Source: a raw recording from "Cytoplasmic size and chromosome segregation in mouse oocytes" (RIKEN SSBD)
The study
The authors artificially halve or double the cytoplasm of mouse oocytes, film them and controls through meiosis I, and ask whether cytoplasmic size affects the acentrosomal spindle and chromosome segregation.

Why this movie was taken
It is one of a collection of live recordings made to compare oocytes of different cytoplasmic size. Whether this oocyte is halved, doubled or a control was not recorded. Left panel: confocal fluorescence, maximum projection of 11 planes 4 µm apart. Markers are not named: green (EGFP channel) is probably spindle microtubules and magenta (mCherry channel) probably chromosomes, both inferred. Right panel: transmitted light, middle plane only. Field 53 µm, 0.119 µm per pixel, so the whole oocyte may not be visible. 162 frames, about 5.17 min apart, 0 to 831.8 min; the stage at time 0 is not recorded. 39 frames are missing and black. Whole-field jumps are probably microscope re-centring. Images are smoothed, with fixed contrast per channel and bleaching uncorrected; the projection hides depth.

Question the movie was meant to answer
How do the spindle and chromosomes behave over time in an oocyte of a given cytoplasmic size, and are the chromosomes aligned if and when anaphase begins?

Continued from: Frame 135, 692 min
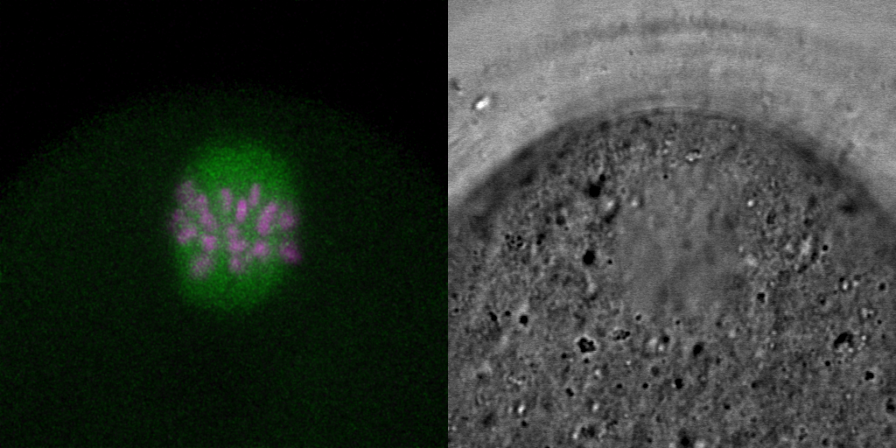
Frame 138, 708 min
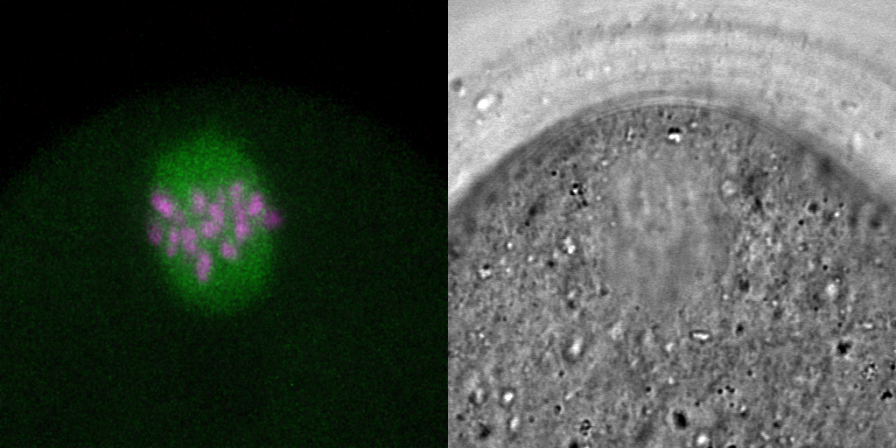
The oocyte continues aligning chromosomes on its meiosis II spindle, about 3.3 hours after anaphase I, but has not made a tight plate. The band's spread along the axis dips from about 12 to 10 µm by 703 min and returns to about 12 µm by 708 min, so there is no net tightening. One or two chromosomes lie toward the deeper pole at 697 min, and one is clearly there at 708 min. Attachment correction could move them, though slight rotation could do the same.

A dimmer chromosome stays at the spindle's flank throughout, just outside the dense microtubule signal, while shifting from about 3 µm on the deeper side to nearly equatorial level. That suggests it is moving into alignment, but the spindle's small tilt contributes.

The spindle appears to lengthen only slightly, from about 20–21 to 22 µm, and its cortical end narrows, perhaps through pole focusing or turning. It stays close to the cortex. Chromosomes remain in one band, so anaphase II has not begun; normally, EMI2 would hold this stage until fertilisation.

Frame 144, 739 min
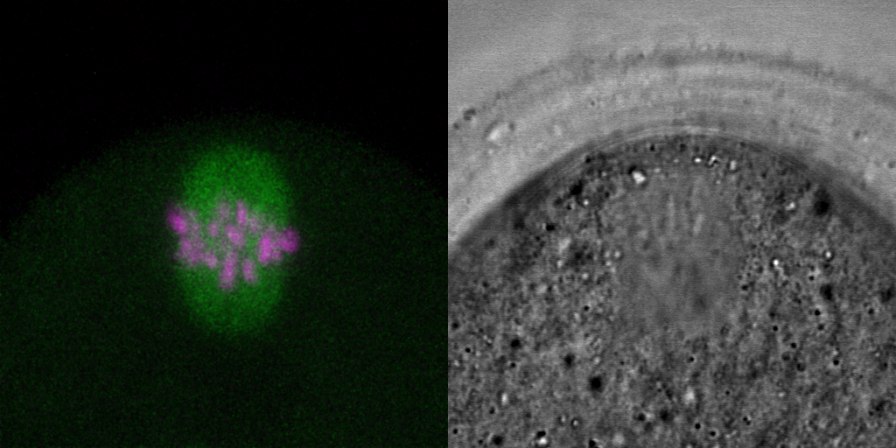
The oocyte is still aligning chromosomes on its meiosis II spindle, with no anaphase II about 3.9 hours after anaphase I. The band stays about 12 to 13 µm deep along the axis through 734 min, with a chromosome repeatedly lying on its cortical side and another on its deeper side. By 739 min the cortical-side one is no longer separate and the band is about 10.5 µm deep. That rejoining could be congression, but 703 min showed a similar brief tightening, so I would not yet call it a stable plate.

Several chromosomes now look like rods parallel to the axis. Sister kinetochores pulled toward opposite poles could contribute, although attachment is not shown.

The spindle ends at 22 to 23 µm long and narrows slightly, from about 15 to 13.5 µm, perhaps through turning. Chromosomes now project beyond the dense microtubule signal on both flanks, so the former flanking outlier looks more like the edge of a wide band. The spindle remains close to the cortex; its small gap fluctuates without clear migration.

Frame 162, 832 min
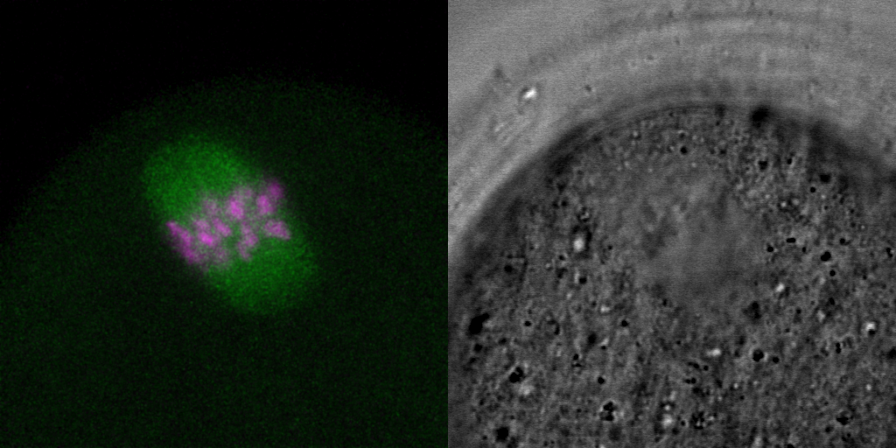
The oocyte holds at a metaphase II-like stage, with no anaphase II about 5.4 hours after anaphase I, while its spindle turns relative to the cortex. The axis wavers at 754 min, then swings by about 40° in the field between 759 and 832 min, ending roughly 20–30° off perpendicular with one end still about 3 to 5 µm from the cortex. In unfertilised mouse oocytes the metaphase II spindle is kept close and parallel to the cortex (PMC8448345); that turn could be starting here, but changed organelles and zona suggest rolling or refocusing too.

Chromosome alignment fluctuates more than it improves. The band is about 10 to 11 µm deep along the axis for most of the interval, spreads to about 12 µm at 775 and 796 min with a chromosome on the cortical side, and is tightest, about 9 µm, at 821 to 827 min. Chromosomes remain in several rows, so this is not a tight plate, although none lies near a pole in the last frames. The spindle lengthens by only 1 to 2 µm, to about 23 µm, and its width hardly changes, so there is no strong sign of pole focusing. EMI2-mediated APC/C inhibition probably sustains the arrest. For meiosis I, the answer remains a loosely aligned band at anaphase, without visible laggards.

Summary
A mouse oocyte builds a spindle without centrioles and divides very unequally, keeping almost all its cytoplasm. Here the nuclear envelope broke down and the nucleolus vanished together between 26 and 31 min. Presumed microtubules, initially four foci on one side of the nucleus, formed a ball by 52 min. Chromosomes individualised by 77 min, and the ball elongated to about 35 µm by 124 min while they remained scattered along it. Congression followed elongation: they gathered into a loose equatorial band by 181 min. The oocyte then stayed in prolonged late prometaphase as the spindle shortened, turned and probably approached the cortex.

Homologues separated at about 501–506 min, roughly 8 hours after envelope breakdown, presumably after APC/C activation. The spindle lengthened, the chromosomes reached its ends by 511 min, the cortex bulged into a polar body, and the spindle narrowed to a bridge by 589 min. The oocyte rebuilt a spindle from about 599–604 min without re-forming a nucleus. Its chromosomes again scattered along an elongated spindle and formed a band by 641 min, which then fluctuated without tightening lastingly through 832 min in a metaphase II-like stage.

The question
Partly. Spindle assembly, elongation and congression are clear (52–212 min). Alignment stayed imperfect: a chromosome was clearly off the equator at 429–444 min, and outliers persisted to 475 min. From 486 to 496 min, just before anaphase, chromosomes formed a band about 10 µm deep with none near the poles: aligned broadly, but not as a tight plate. The outliers had merged into the band's rim, through late alignment or a changed viewing angle. Two sets with similar amounts of chromosome signal separated at 506–522 min without a visible laggard or bridge, and none appeared at 589 min. Projection could hide a laggard, and equal chromosome counts were not established. The size class is not recorded. The cortex fits a circle about 70 µm across, larger than the roughly 62 µm of two other oocytes in the set, so this one is probably not halved, with low confidence. One movie cannot show what cytoplasmic size does; that needs comparison with identified oocytes.

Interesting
1. Chromosomes at the outer edge of the spindle often look brighter and rounder than those inside (124 min; the straggler at 429–444 min; a bright pair at 475 min). They may be weakly attached and not under tension: in other mouse oocytes, outer chromosomes stretch later and merotelic attachments are commoner there (PMC12457643). Overlap or depth could also explain it. Low confidence; test with kinetochore labels, cold-stable microtubules and three-dimensional tracking.

2. The meiosis I spindle shortened from about 34 to 26 µm within about 25 min (212–238 min) and stayed short, while the chromosome band narrowed, which tilt would not produce. Three other oocytes in the set also showed spindles that lengthened and then shortened well before any anaphase. Pole focusing or a changing sliding balance could do this. Moderate confidence; test with three-dimensional pole tracking and graded KIF11 inhibition.

3. At 589–594 min the bridge's neck lay near the oocyte's chromosomes, leaving about three-fifths of the projected microtubule signal on the polar body side, yet the oocyte had a new spindle within about 10 min. It may combine fresh nucleation with the microtubules it kept. Low confidence, because the view is oblique; test by photoactivating tubulin before the furrow closes and following its fate.

